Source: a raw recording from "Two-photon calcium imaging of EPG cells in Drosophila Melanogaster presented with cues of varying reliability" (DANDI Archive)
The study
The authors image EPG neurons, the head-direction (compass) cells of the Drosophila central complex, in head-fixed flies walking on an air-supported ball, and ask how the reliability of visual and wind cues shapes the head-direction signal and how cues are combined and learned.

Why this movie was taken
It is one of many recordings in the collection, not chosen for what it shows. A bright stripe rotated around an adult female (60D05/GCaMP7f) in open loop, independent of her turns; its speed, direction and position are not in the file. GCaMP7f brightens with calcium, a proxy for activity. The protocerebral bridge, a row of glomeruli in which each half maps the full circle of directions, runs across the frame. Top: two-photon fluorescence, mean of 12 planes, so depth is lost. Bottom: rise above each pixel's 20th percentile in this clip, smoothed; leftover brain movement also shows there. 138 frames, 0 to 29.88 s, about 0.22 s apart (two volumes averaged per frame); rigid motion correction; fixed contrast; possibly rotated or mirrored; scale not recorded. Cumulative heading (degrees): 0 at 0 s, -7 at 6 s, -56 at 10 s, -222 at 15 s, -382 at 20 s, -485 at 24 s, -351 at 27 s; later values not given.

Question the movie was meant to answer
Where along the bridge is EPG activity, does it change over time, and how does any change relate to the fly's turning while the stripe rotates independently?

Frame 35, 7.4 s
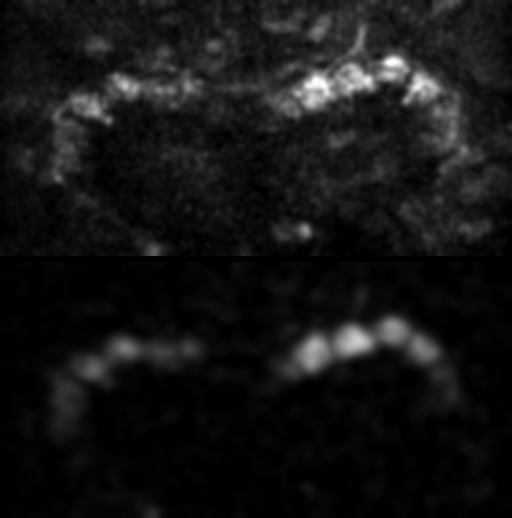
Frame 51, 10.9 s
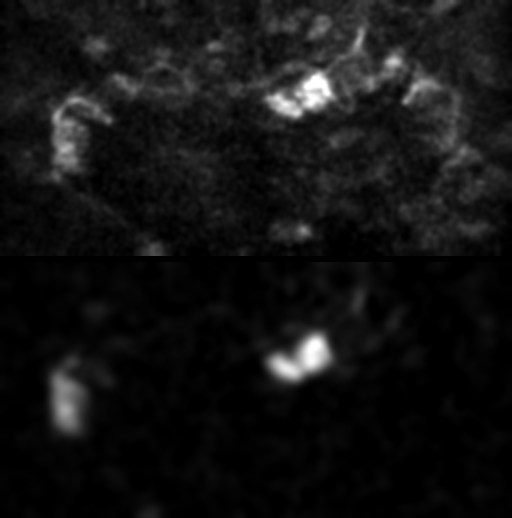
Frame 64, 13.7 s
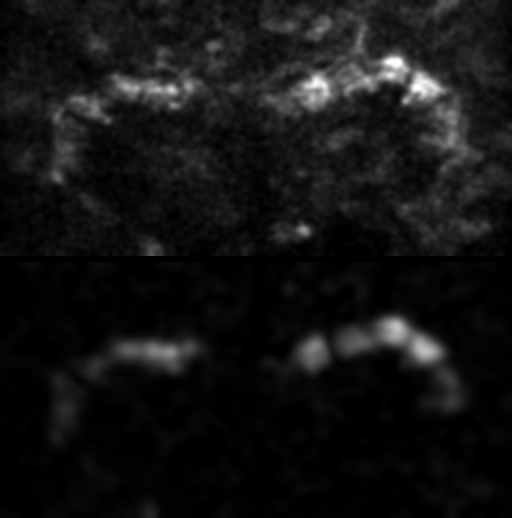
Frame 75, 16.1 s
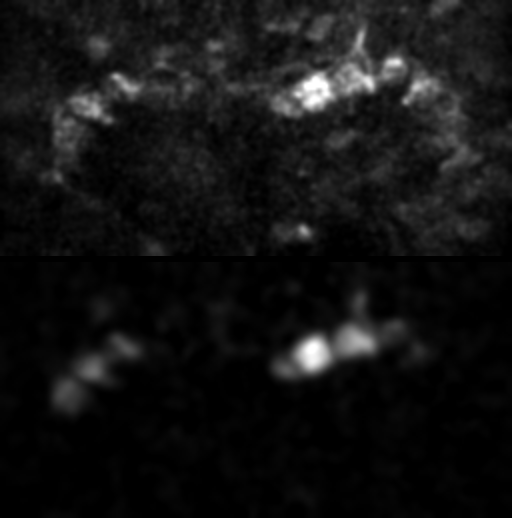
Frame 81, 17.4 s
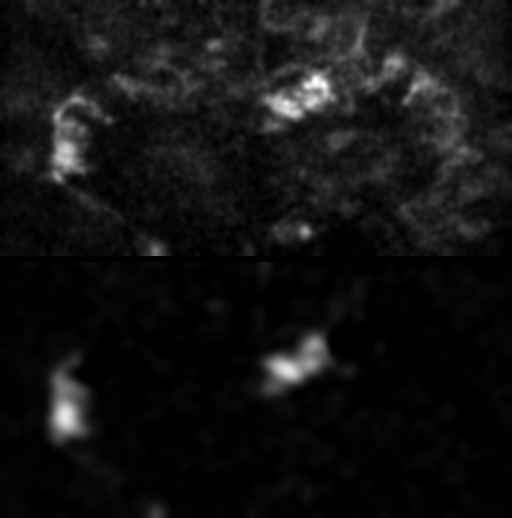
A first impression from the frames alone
The fly may be following the stripe, so self-motion opposes vision. Seen and given: sweeps always return the same way, while heading falls by about 478° between 6 and 24 s. Known: in closed loop, vision and self-motion should move the bump the same way for a given turn. The notes report that negative turns in another fly's closed-loop recording move it in the fall-back direction. Inference: if orientation matches, the open-loop stripe moves the bump the way positive turns would, meaning the stripe rotates in the same sense as the fly's negative turning. The fly could be making an optomotor or tracking response, whose self-motion signal pushes the bump against the visual drive. That would explain why fall-backs coincide with negative turning.

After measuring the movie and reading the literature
Fly may turn with the stripe; compass unaffected
In this one clip the fly's net turning probably went the same way as the rotating stripe, but only one or two of four other clips agree, and between wraps the compass signal kept pace with the stripe with no measurable lasting pull from the fly's turning.

Two tests bear most on this idea, and neither supports it well. Stripe-following repeats in only 2 of 4 other open-loop movies, or 1 of 4 once the first two seconds are dropped. The decisive test, turning against the stripe's velocity and position, cannot be run, because the stripe is not in the file.

What is seen is clear. The bump runs right to left along both halves of the bridge in five of five sweeps, at 61 deg/s by two methods, matching a 60 deg/s block in the paper's protocol. Heading falls 478 deg between 6 and 24 s.

The direction argument needs a calibration. In closed-loop fly 35 bump and heading move oppositely (15 of 15 large turns), as the paper says they should. If fly 64 is imaged in the same orientation, which is inference, the stripe moved in the sense of the fly's negative turning. So the reader's geometry holds conditionally. Cause is untested. The same fly with the bump reversed turned +94 deg, the right sign, but its interval touches zero and most of the turn falls in the last two seconds. Fly 62 (-593 deg) and fly 63 (+159 deg) turned against the inferred stripe. Published flies also turn both with and against rotating patterns.

Did self-motion oppose vision in the bump? No lasting effect is seen in this movie. Offset to a constant drive was 40, 38 and 39 deg in successive thirds, although heading changed by -55, -325 and +29 deg, and the rate was unchanged while the fly turned at -30.6 deg/s. Injecting self-motion into the real trace shows the measurement works: a sustained gain of only -0.1 would have moved the offsets to 59 and 80 deg, and a full-gain push decaying over 0.25 s would have been found. A half-gain push that brief would be missed. Fly 63 gave correlations of both signs in its two movies, which I cannot explain.

The wraps leave one possibility. Two of two forward wraps had positive turning and three of three fall-backs negative turning, but five events cannot reach p below 0.10, and one fall-back had almost no turning in one window. Fall-backs light the whole bridge faintly, more like a hand-over than a travelling bump; plane and volume averaging could add to that blur. Six wraps in fly 63 show no link.

Visual control of the bump and optomotor turning are known; the nearest paper opened is the source, whose inverted-gain experiment shows vision initially winning. Its Extended Data Fig. 7 probably includes these recordings, but I could not see it. Only the wrap idea would be new, and it is unproven.

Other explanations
1. Spontaneous turning bias that happened to share the stripe's direction. For: CIs of turning include zero in main, rec_15982062, rec_15982059 and rec_15982045; only 2 of 4 other movies agree (1 of 4 after 2 s). Against: sign change between the two movies of fly 64. About 55%.
2. Position-dependent tracking or saccades rather than motion following. For: turn velocity is modulated at the stripe frequency (main 20.5 deg/s, p=0.053; three of four others p<0.05). Against: rec_15982062 p=0.22; the permutation ignores autocorrelation; 1 Hz heading samples against 0.5 Hz stimuli; folded values are scattered. About 15%.
3. For the wraps: visual hand-over (bump fades in one place, reappears in another when the stripe is weak or unseen) rather than self-motion. For: whole-bridge faint activity; in fly 63 fall-backs had turning +7.3 and -4.2 deg/s and forward wraps -2.0, -2.3, +21.4, +3.4. Against: main's two forward wraps are the two with positive turning. Blind zone is inference, as azimuth is unknown. About 60%.
4. Fly 64 mirrored relative to fly 35, reversing the direction inference. About 20%; it would make the turning anti-directional.

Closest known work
Nearest opened: PMC12321575 (passages read), same data. Same: visual/self-motion conflict, with vision initially winning. Differs: closed loop with inverted gain. Left as new: only a possible turn-dependent wrap path, unproven.
PMC9729112 (passages read): open-loop bar at about 18 deg/s, missing panel behind the fly, positions 150-210 deg excluded as unseen. Same stimulus kind and a possible reason for ambiguous wraps; differs: slower, plasticity question.
PMC10522332 (passages read): walking flies turn with rotating patterns, then sometimes against them at high contrast. Same behaviour class; differs: gratings or random patterns, no compass imaging.
PMC5440168 (passages read): P-EN self-motion updating; cites strong visual control of E-PG and bump resetting by cue jumps. Differs: darkness or closed loop.
PMC10115446 (not opened, abstract only): saccadic bar tracking and smooth optomotor stabilisation.
PMC4704792 and PMC12724720: the first is not in the open collection, the second opened with no match for open loop or optomotor.

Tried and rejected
Residual bump position against turn velocity, main: none after removing stripe-locked harmonics (lags -1 to 2 s, r 0.24 to -0.08, p at least 0.14); without removal r -0.35 at 2 s, p 0.09. Against my reading: the same regression without outlier filter gave r -0.37 (p 0.04) in rec_15982045, the sign expected of self-motion, and r 0.46 (p near 0) in rec_15982059, the opposite sign, both fly 63; not interpreted. Sensitivity by injection: the regression alone misses sustained drift, which the offsets catch; it finds decaying pushes except the weakest and briefest. The drive rate was fitted to the same data, but uneven turning cannot be absorbed by a constant rate. Locking elsewhere: offsets by third 6, 1, 3 (rec_15982045, heading -206, 36, 19) and within about 21 deg in rec_15982059 and rec_15982062; rec_15982042 not tested. rec_15982042 phase estimate was ambiguous, but its direction survives removal of the bright spot: 0.70-0.73 against 0.29-0.33. Unwrapped net displacement at about 185 deg/s rejected: wraps last one or two frames. Wrong PMC number in a check ignored.
Processing: summing 12 planes, averaging two volumes (0.22 s) and smoothing could blur a fast wrap into whole-bridge activity and make its path ambiguous, and the 20th-percentile baseline affects only the bottom panel; none could create a steady directional sweep. The 30-s excerpt and 1 Hz heading (ending at 27 s) do limit the turning claim.

